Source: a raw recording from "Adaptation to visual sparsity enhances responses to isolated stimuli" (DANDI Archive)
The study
The authors use two-photon microscopy to image genetically targeted motion-vision neurons in the optic lobe of living, head-fixed Drosophila viewing light and dark patterns. They ask how these neurons adapt to stimulus sparsity, that is, whether contrast changes are rare and isolated or dense.

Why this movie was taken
It is one of many recordings across cell types and flies, not chosen for what it shows, so it may be uneventful. Tm3 neurons (ON-pathway medulla cells) of a 2-7-day-old female express GCaMP6f (+; UAS-GC6f/+; Tm3/+), brighter with more calcium. Top: background-subtracted fluorescence. Bottom: change from each pixel's clip median (grey none, white brighter, black dimmer). One optical plane; first minute of 15 min; 195 frames, each averaging 4 raw frames, about 0.31 s apart at the stated 13 frames/s (the file also carries a conflicting rate of 3). Averaging and smoothing blur fast or fine signals. Stimulus identity and times, and scale, are not recorded; orientation may be rotated or mirrored. Speckle is photon noise; paired black and white edges may be tissue motion; faint stripes may be stray stimulus light. No motion or bleaching correction was added by those preparing the clip.

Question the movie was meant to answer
Does calcium in Tm3 neurons change during visual stimulation, and if so where, when and in what direction?

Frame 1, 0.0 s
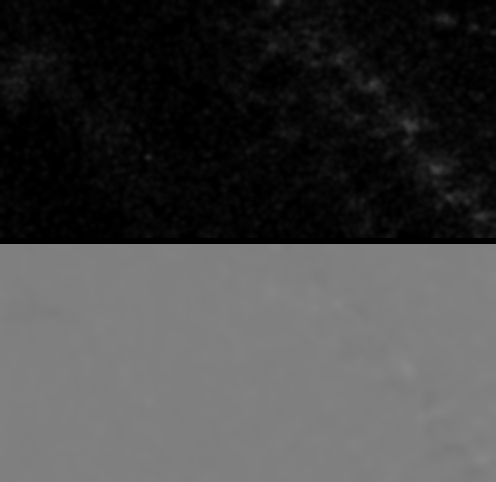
Tm3 neurons carry brightness increments through the fly's medulla. Known from other work: photoreceptors drive the lamina cell L1, whose glutamate release falls when light rises. This relieves inhibition on Tm3, which depolarises, admits calcium through voltage-gated channels and excites targets including T4 motion detectors with acetylcholine. Tm3 arbors repeat roughly column by column across the medulla, branching in outer layers and again near T4 dendrites, with an axon continuing to the lobula. GCaMP6f reports the calcium in these processes, so the experiment can probe whether ON responses rescale when contrast changes go from rare to dense.

At this moment the Tm3 terminals look close to their resting calcium. A chain of small, spaced varicosities runs obliquely through one side of the plane, probably one medulla layer with neighbouring columns side by side, and a dimmer, diffuse band on the opposite side may be another layer of arbors. The neurons sit near their clip median, the change map being almost flat, with only a faint excess at one varicosity in the chain and weaker patches along it. Those are too small to separate from photon noise or slight movement, so no visual response can be claimed yet.

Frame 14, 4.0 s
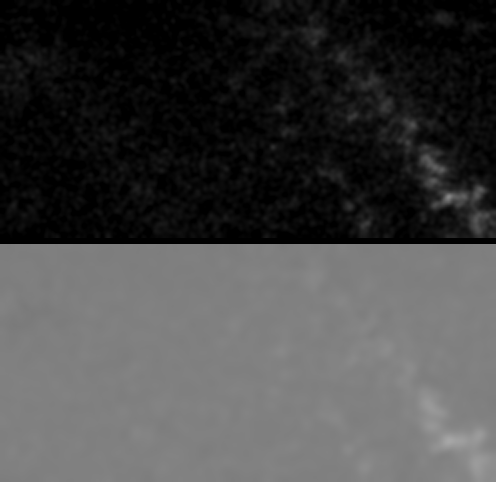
Tm3 neurons begin to take up calcium at the very end of this interval, the first convincing activity here. For about 3 s the terminals stay at or slightly below baseline, apart from a faint lift in the near and middle chain around 3.4 s that is gone by 3.7 s. By 4.0 s the far end has risen about threefold, with smaller rises toward the middle and almost none at the near end. This rise has no matching dark edge, which argues against tissue shift.

Photon noise also jumps in unlabelled tissue at 4.0 s, by more than the neurons' own light would explain. That probably marks stray stimulus light switching on late in this averaged frame, so Tm3 is caught at the first instant of an ON response. The far-to-near gradient then need not mean that brightening reached one group of columns first: image lines are scanned in sequence, and the lines scanned last would catch more of the response. A small real lead in those columns remains possible.

Fainter patches in a parallel row beside the active stretch also brighten, perhaps other arbors of the same cells. The brightest cluster of the opposite diffuse band shows no clear response yet.

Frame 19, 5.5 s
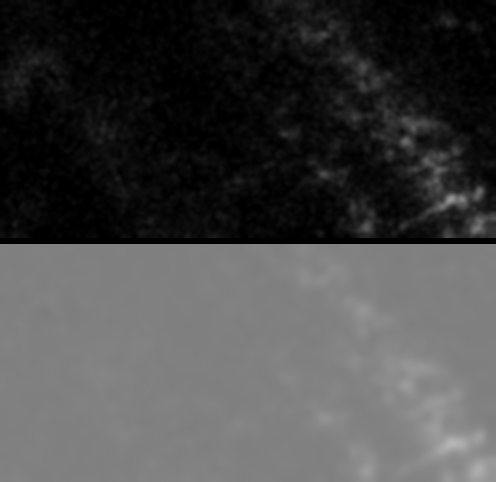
Tm3 neurons along the whole visible chain now take up calcium almost together, then largely clear it. Between 4.0 and 4.3 s nearly every varicosity brightens steeply, to about ten times its resting signal; the level peaks by 4.6 s and falls to roughly a fifth by 5.5 s, slowest at the far end. Photon noise in unlabelled tissue stays raised across the whole field from 4.3 to 4.9 s and drops by 5.2 s, as expected from stray light of a wide flash lasting about 1 s. The shared rise is therefore probably a response to a light step reaching many columns at once.

Calcium is already falling at 4.9 s, while that stray light persists, so Tm3's response is partly transient within the step. The later fall mixes repolarisation and calcium extrusion with GCaMP6f's own decay, so it does not measure adaptation.

Thin neurites running from the chain toward the parallel row also light up, supporting the idea that both rows are arbors of the same cells at different depths. The opposite band responds too: it is dim, but more than doubles by 4.6 s and keeps about a third of that rise at 5.5 s, so it probably holds driven arbors of Tm3 rather than only background.

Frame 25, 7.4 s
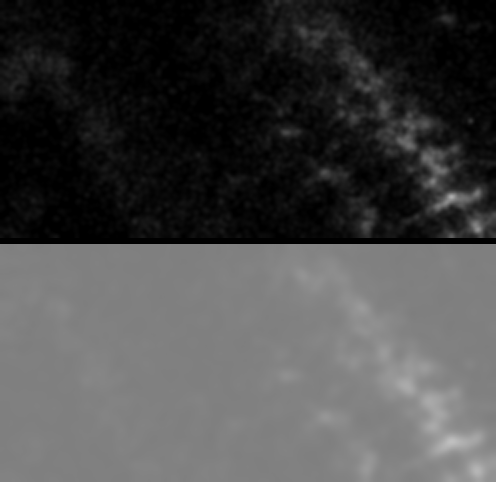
Tm3 neurons along the same chain go through a second shared calcium transient, now mostly over. After sinking close to baseline at 5.8 s, the varicosities rise together at 6.2 s, peak at 6.5 s, stay high at 6.8 s and fall to about 30% by 7.4 s, slowest at the far end. Photon noise in unlabelled tissue rises again from 6.2 to 7.1 s and drops by 7.4 s, so the calcium is probably driven by a second wide flash about 2 s after the first, not by spontaneous network activity. Calcium again falls well before that light ends, which fits a transient ON response.

The whole chain has reached about a third to a half of its peak at 6.2 s, and the parallel row has done so too. There is thus no resolvable lag between the two sets of arbors, as expected if they belong to the same cells.

The opposite band rises with this flash as well, from about 1.5 to more than 2 times rest. Its brightest cluster reaches its maximum at 7.1 s, two frames after the chain, and keeps more than half of its signal at 7.4 s, so calcium probably builds and clears more slowly there. Two transients are too few to judge adaptation.

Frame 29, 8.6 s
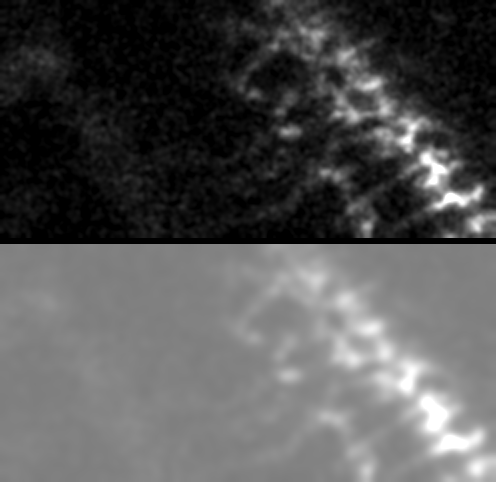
Tm3 neurons load calcium a third time, again across the whole chain at once. They lie close to baseline by 8.0 s, with a small residue left at the far end. By 8.3 s nearly every varicosity is strongly up, and the level climbs further at 8.6 s. The rises at about 4.0-4.3, 6.2 and 8.3 s are spaced roughly 2 s apart. Photon noise in unlabelled tissue returns with each, starting weakly at 8.0 s before calcium moves. Stray light that precedes the rise makes a train of wide flashes the probable cause, and spontaneous activity unlikely.

The parallel row and the neurites leading to it are already up at 8.3 s with the chain, so any true delay between them is below one frame. Finer processes beyond that row emerge by 8.6 s, perhaps axons heading deeper toward the opposite band.

That band rises with the chain, nearly doubling between 8.0 and 8.6 s, to about three times its first resting level. It had not fully cleared the previous load, so its calcium begins to step upward. The chain's transient has not yet decayed, so its size says nothing firm about adaptation.

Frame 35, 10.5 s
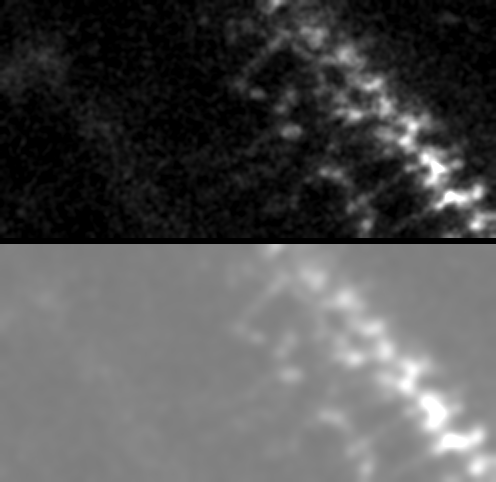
Tm3 neurons finish their third transient and begin a fourth, so calcium enters in brief, repeated bouts. The chain has lost nearly a third of its load at 8.9 s, while photon noise in unlabelled tissue shows that stray stimulus light is still on; it falls further once that light ends by 9.2 s and lies nearly at baseline by 9.8 s. Tm3's calcium response is therefore transient within the light step, and the return to dark probably completes the fall.

At 10.2 s the stray light is back and the varicosities rise again partway, somewhat more at the far end; by 10.5 s the whole chain, the parallel row and their connecting neurites are strongly up. The fourth onset keeps the roughly 2 s rhythm. The far end's slight lead can come from lines being scanned in sequence during the onset, although a small real lead remains possible.

The far end's third load, summed over the cycle, is about a quarter smaller than its first, while the near end's is only about a tenth smaller. This could be early adaptation or a slight change of focus. The opposite band follows the rhythm too, but clears less completely: it bottoms at about twice rest at 9.8 s, then climbs again with the fourth flash.

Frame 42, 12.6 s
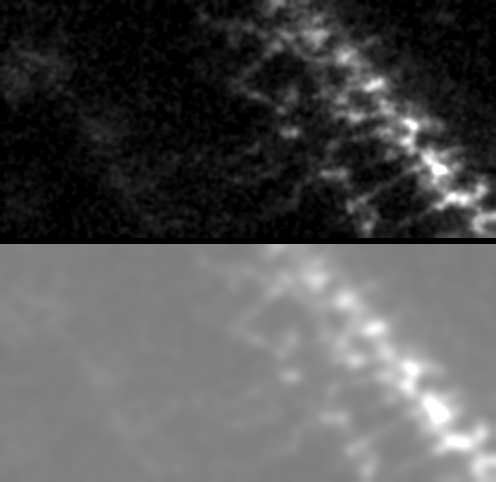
Tm3 neurons clear their fourth calcium load and take up a fifth. Calcium in the chain is already slipping at 10.8 s, falls steeply by 11.1 s, leaves a faint residue at 11.7 s and is close to baseline by 12.0 s, so these terminals reset each cycle without visible build-up.

At 12.3 s the whole chain rises partway, then climbs to about the previous level at 12.6 s along with the parallel row and connecting neurites. The fifth onset keeps the 2 s rhythm and again comes with raised photon noise in unlabelled tissue, so it is probably locked to a wide flash.

The responses are no longer all equal. The near end's load stays within about a fifth of its first size, but the far end's has shrunk by more than a third over four cycles, and the parallel row's peaks by roughly a quarter or more. Clipping at the display limit can only hide such a decline. Local adaptation is possible; so is a tilt or drift in focus.

The opposite band stays visible at 12.0 s while the chain is dark because it has not emptied: it is still nearly twice as bright as before the first flash, then rises again by 12.6 s. It probably contains arbors or other Tm3 compartments with slower calcium clearance.

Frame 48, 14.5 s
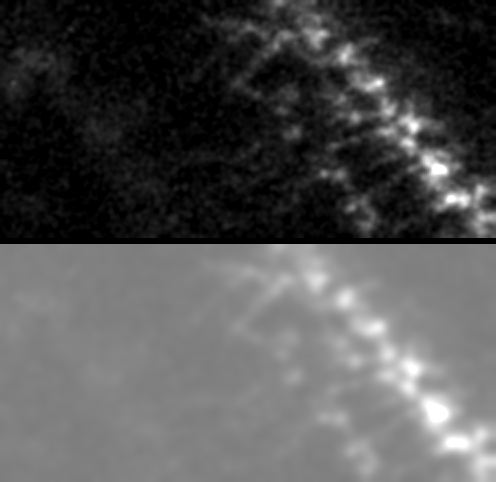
Tm3 neurons again shut off calcium entry, clear the load and start a sixth transient. The fifth has already begun to fall by 12.9 s, so its peak was at about 12.6 s. The terminals drop steeply by 13.2 s and are near baseline by 13.8 s, with chain, neurites and parallel row fading together. Pumps and exchangers probably clear the calcium, though the indicator's own unbinding also slows the measured fall.

The opposite band behaves differently. Its brightest cluster peaks at 12.9 s, one frame after the chain, and still holds more than twice its original resting level at 13.8 to 14.2 s, before climbing again at 14.5 s. Slower clearance there lets successive loads add up.

At 14.2 s stray light is already back, by the photon noise in unlabelled tissue, but only the far end rises faintly; by 14.5 s the whole chain is strongly up. That frame probably caught the first tenth of a second or so of the response, with the lines scanned last showing most.

Summed over its cycle, the far end's fifth load is over 40% below its first, while the near end's is almost unchanged. This uneven decline could be local adaptation, or a slow tilt in focus that also leaves some parallel-row sites fainter.

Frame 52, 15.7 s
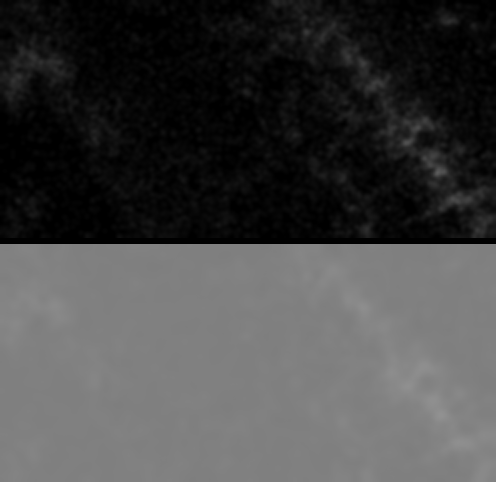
Tm3 neurons complete their sixth calcium transient and return almost to rest. The chain holds its high level from 14.5 to 14.8 s, drops steeply by 15.1 s, while stray light is still on, and leaves only about an eighth of its rise by 15.7 s, again all along its length. At the near end six cycles show no loss of response. The far end's load stays about 40% below its first and the parallel row's peaks remain mostly lower too, but neither falls further from the fifth cycle, so any adaptation or focus change has levelled off.

A thin, straight neurite joining the far part of the chain to the parallel row becomes clearer at 14.8 s and remains visible at 15.1 s while the varicosities dim. It may have filled with calcium slightly later, which fits the unfinished rise at 14.5 s, or slight movement may have brought it into the plane.

The opposite band peaks with the flash as well, at 14.8 to 15.1 s, at over three times its first resting level. At 15.7 s its brightest cluster still holds more than half of that rise while the chain is nearly empty. This is slow clearance of calcium gained during the same ON response, not a response of opposite sign.

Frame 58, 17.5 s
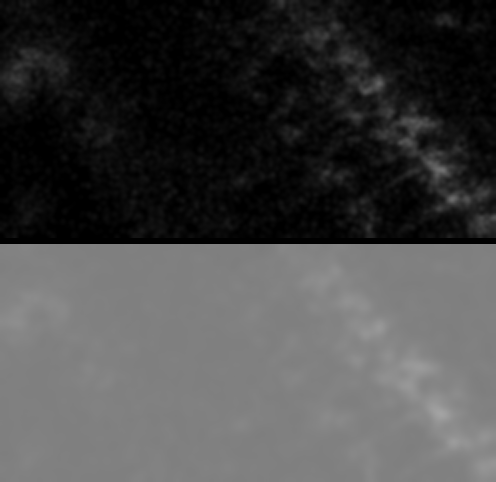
Tm3 neurons run through a seventh calcium cycle, from rest to a shared peak and most of the way back. The chain is near baseline at 16.0 s, rises partway at 16.3 s, peaks at 16.6 s and is already falling at 16.9 s, leaving about a fifth by 17.5 s. The onset again comes about 2 s after the last, with stray light on from 16.3 to 17.2 s by the photon noise, as expected for a transient ON response to a flash lasting about 1 s. The seventh peak is slightly larger than the fifth and sixth, so the far end's earlier decline has not continued, although its total load is still over a third below the first.

The straight neurite to the parallel row is barely visible at 16.3 s, clear at 16.6 s and traceable at 17.5 s. Its recurrence favours calcium filling a fixed process over chance movement into the plane; weak signal could explain its late appearance.

The opposite band climbs in step with this cycle to its highest level yet, at 16.6 to 17.2 s, over three times its first resting level, and most of that remains at 17.5 s. Between flashes it no longer returns below twice rest. Its brightest cluster thus accumulates calcium across the train, while the chain resets.

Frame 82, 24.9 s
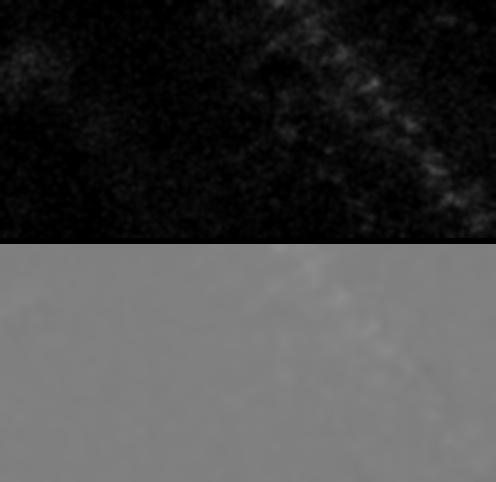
Tm3 neurons drop out of their rhythm and stay near resting calcium for most of this interval. The seventh load has cleared by 18.5 s, and no further transient follows: the chain lies at or slightly below its clip median until about 23 s, through several expected peaks. The photon noise that marked stray stimulus light also stops after the seventh flash, at about 17.3 s. The flash train has therefore probably ended, and loss of drive rather than adaptation explains the silence.

The opposite band clears much more slowly. Its brightest cluster is still well above rest at 18.8 s, when the chain is empty, and approaches rest only at about 21 to 22 s. A steady decline of this kind, with no matching dark edge, favours slow calcium removal in that compartment over movement.

From 23.7 to 24.9 s, varicosities along the near and middle chain brighten weakly, to about twice rest, while the far end, which gave the largest signals earlier, rises less. This different pattern may be local, weaker drive to those columns, though slight drift in focus could produce it.

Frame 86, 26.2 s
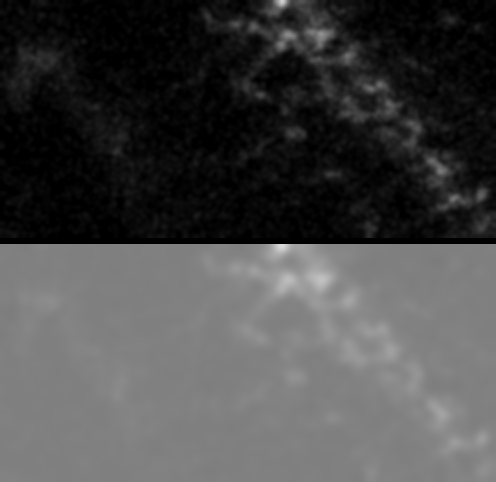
Tm3 neurons become strongly active again, but different stretches of the chain now take up calcium at different times. At 25.2 s a rise spreads along the chain, strongest at the far end. By 25.5 s the near end has fallen back while the far half stays high, and by 25.8 s the far half is fading too. At 26.2 s the near end jumps to the highest level, with fine neurites around it; the middle brightens a second time, and the far end changes little.

Unlike the shared 2 s cycles, this fits columns driven separately by local brightening, probably a patterned or moving stimulus. One far-to-near sequence cannot establish motion direction. The near end's strong response shows that the far end's usual dominance is not simply a fixed difference in signal size.

The absence of paired dark edges favours calcium entry, although a slight focus shift may add to the newly distinct neurites. The opposite band stays low while the far half is active and rises only at 26.2 s, together with the near end. The thin neurites leaving the near end point toward it, so the two are probably arbors of the same or neighbouring columns at different depths.

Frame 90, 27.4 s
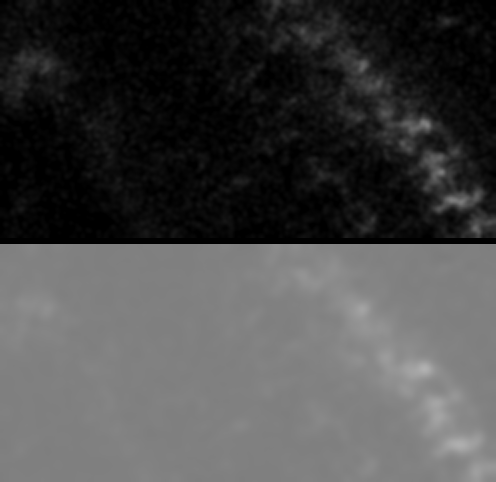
Tm3 neurons carry the near-end activity into a strong transient along the whole chain, with different stretches slightly out of step. The near end, already up at 26.2 s, is joined by the middle and far end at 26.5 s. It is fading by 26.8 s while the far half peaks, and by 27.4 s a moderate load remains, about a quarter of the peak at the near end and over 40% at the far end. Parallel-row sites follow the same order: those nearer the near end are visible first and the farther ones brighten at 26.5 s, as expected if both rows belong to the same columns.

This looks like two near-first cycles about 1.3 s apart, because the near end also faded first at 25.5 s. Brightening probably travels across neighbouring columns, as with a moving edge or grating. The far end's slow decay alone is weak evidence, since it also lingered in the early shared cycles; the near end's early rise is stronger.

The opposite band reaches almost three times rest at 26.5 to 26.8 s, just after the near end, and its brightest cluster keeps about 70% of that at 27.4 s. It again clears more slowly than the chain.

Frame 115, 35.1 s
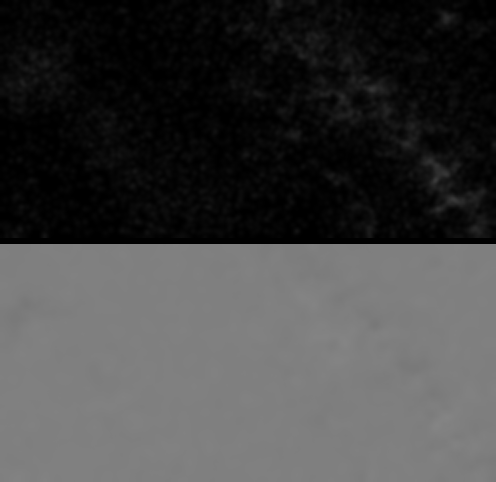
Tm3 neurons clear the last transient and fall quiet, with no strong calcium rise from 28.6 to 35.1 s. The chain is already at about its median at 28.6 s, and the near-first cycles about 1.3 s apart have stopped. Most likely the pattern left these columns or the stimulus paused, leaving Tm3 without fresh ON drive; adaptation cannot be judged without knowing what the fly saw.

The opposite band empties later. Its brightest cluster is still about half again above rest at 28.6 s and reaches rest only at about 30 s. The same slow tail followed the flash train, so it is probably a property of that compartment, such as slower calcium removal, rather than chance movement.

The slight darkening along the chain need not mean active inhibition, since the median includes earlier activity and probably lies above true rest. Toward the end, from about 34.8 to 35.1 s, the far varicosities and some middle neurites become a little more distinct. Resting calcium may be creeping up, but at 35.1 s weak bright and dark patches lie close together, so slight movement or focus drift is at least as likely.

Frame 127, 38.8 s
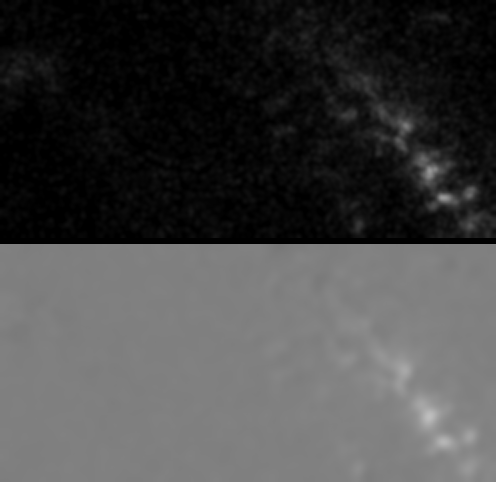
Tm3 neurons leave rest, and calcium activity shifts toward the far end of the chain. The terminals lie near their median until 36.3 s, so the slow resting rise considered earlier was probably slight movement or focus drift. A middle stretch brightens weakly at 36.9 s, and by 37.5 s the near end and middle are both up. By 38.2 s the near end is fading while the far half climbs, and at 38.8 s the far varicosities are strongest. A parallel-row site beside them also lifts.

Cells in neighbouring columns are probably driven in turn by a slowly moving bright pattern, with each load decaying as the next group responds. Because the middle preceded the near end, the order is not a clean sweep; separate local brightenings remain possible, and views 0.6 s apart could miss faster cycles. The tissue has shifted slightly, but the large, unpaired far-end rise favours calcium entry. The opposite band stays essentially flat.

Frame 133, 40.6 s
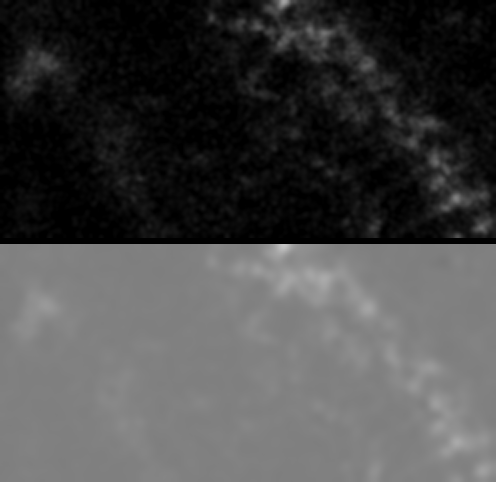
Tm3 neurons turn the far-end activity into a strong transient that moves back along the chain. The far varicosities climb steeply to a peak at about 39.4 s, the middle follows by 39.7 s, and arbors at and beyond the near end peak at 40.0 s and stay high at 40.3 s, while the far half is already losing calcium. By 40.6 s a moderate load remains, about half the peak at the near end and a fifth at the far end. The parallel row and its straight connecting neurites fill and fade with their neighbours in the chain, far sites first.

This far-first order opposes the near-first cycles at about 25 to 27 s, so a bright pattern probably crossed these columns the other way. A single pass cannot establish reversed motion, but the order is not merely the far end's larger signal: each stretch peaks later than the one before it.

The opposite band stays near rest while the far end peaks at 39.4 s, then rises almost threefold by 40.3 s with or just after the near end, which its neurites point toward. Calcium entry into arbors aligned with the near-end columns explains this timing better than a focus shift, though slight sideways drift may sharpen new processes.

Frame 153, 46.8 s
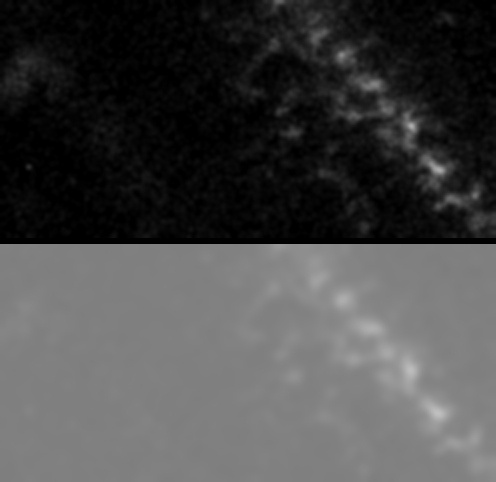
Tm3 neurons clear the last load, rest for several seconds, then take up calcium again along the whole chain. The far half is back near its median by 41.5 s while a near-to-middle stretch stays weakly raised, so clearance also ends far-first, as expected if those columns were driven earlier. From 42.8 to 44.6 s the chain lies at or slightly below its median, probably because ON drive has paused.

At 45.8 s one site at the near end brightens, with a faint lift in the far half. The near end has about tripled by 46.2 s while the far end is still at rest, and by 46.8 s the middle and far varicosities are strongly loaded and the parallel row rises too. The activity therefore begins near-first, over more than half a second, as if brightening spread from those columns.

The side processes at the near end do not return strongly, so local drive during the previous pass, or a small focus shift, remains plausible for them. The opposite band empties more slowly than the chain, reaching rest only at about 44 s, and rises again from 46.2 s after the near end, to over half again above rest by 46.8 s.

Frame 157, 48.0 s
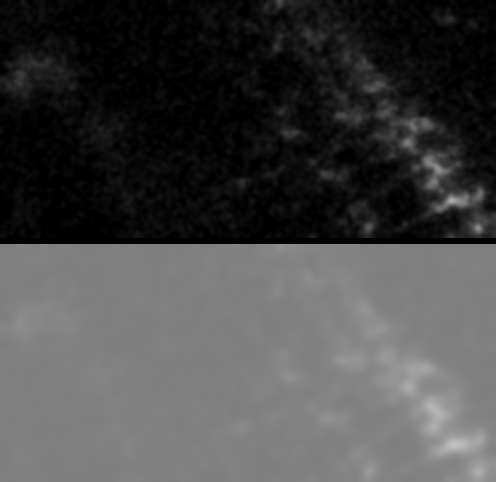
Tm3 neurons complete a large calcium transient shared by the whole visible chain. The partial rise at 46.8 s becomes a steep jump by 47.1 s, peaks at 47.4 s, then falls to about a third at 48.0 s, slightly more at the far end. The main jump comes within one frame along the chain, but it builds on calcium that had risen at the near end first, and the near end had reached over half of its peak by 46.8 s when the far end was at a fifth. A local brightening followed by a wider one would fit.

Photon noise in unlabelled tissue does not return to the level of the early flashes, so this is probably not the same bright flash; a dimmer or patterned stimulus is more likely. One transient cannot show that the rhythm has resumed.

The parallel row, its straight connecting neurites and finer processes beyond it load by 47.1 s, as expected if calcium rises throughout arbors of the same cells. Far varicosities again reach the display limit, and the parallel row peaks above its level late in the flash train, so responsiveness is not lost.

The opposite band peaks with the chain at 47.4 s, near three times rest, and keeps over 60% at 48.0 s. Its slower fall again points to slower calcium clearance.

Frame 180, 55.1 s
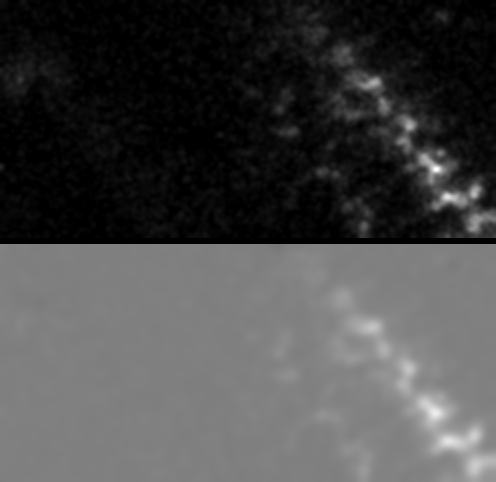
Tm3 neurons clear the shared transient, rest for several seconds, then take up calcium again, this time starting toward the near end. The chain is at or slightly below its median from 49.2 to 52.6 s. The quiet view at 49.2 s, about 2 s after the last peak, indicates that the early rhythm did not resume.

From 53.2 to 53.8 s near-to-middle varicosities load moderately while the far end barely rises; the far half follows weakly by 54.5 s. A second, stronger rise then starts in the middle at 54.8 s and reaches the far end at 55.1 s, now the strongest. Parallel-row sites follow the same order, as expected for arbors of the same columns. Bright patterns probably reached the nearer columns first in both steps, opposite to the pass at about 39 to 40 s. Near-to-middle varicosities remain high at 55.1 s because they took up calcium afresh at 54.8 s, so ON drive there was renewed.

The opposite band takes about 3 s to clear its earlier load, then lifts only slightly by 55.1 s, while the chain's far half loads strongly. The very near end of the chain is also only weakly active, which fits a band that belongs to those columns.

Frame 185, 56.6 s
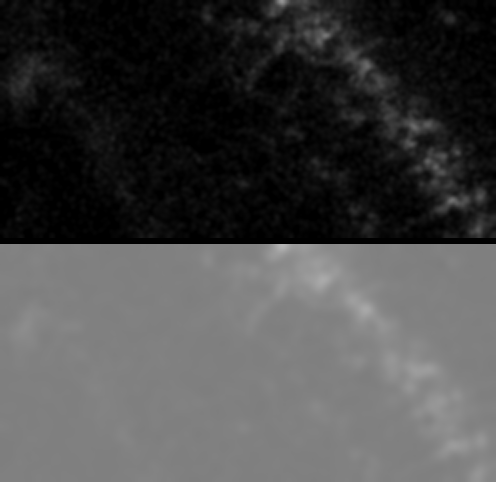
Tm3 neurons drive calcium to a peak at the far end, then shift it back toward the near end before clearing. The whole chain climbs to 55.4 s, with the far half and its parallel-row sites strongest. The near end is already fading at 55.7 s, but by 56.0 s it and finer arbors beyond it load afresh. They peak at 56.3 s while the far half unloads, and by 56.6 s the far half is nearly clear but the near end still holds over half of its peak.

This closely repeats the course of about 37.5 to 40.6 s: near and middle first, a far peak, then near-end arbors 0.6 to 0.9 s later. The two far peaks are 16.0 s apart, which favours a repeated patterned stimulus over chance activity. The near-first spread at 53 to 55 s is thus probably one part of a there-and-back sequence or of separate local responses.

The opposite band again stays low while the far end peaks and rises from 56.0 s with the near end, to more than twice rest at 56.3 s. The same coupling held at 26 and 40 s. That recurrence favours calcium in deeper or shallower arbors of the near-end columns over tissue movement.

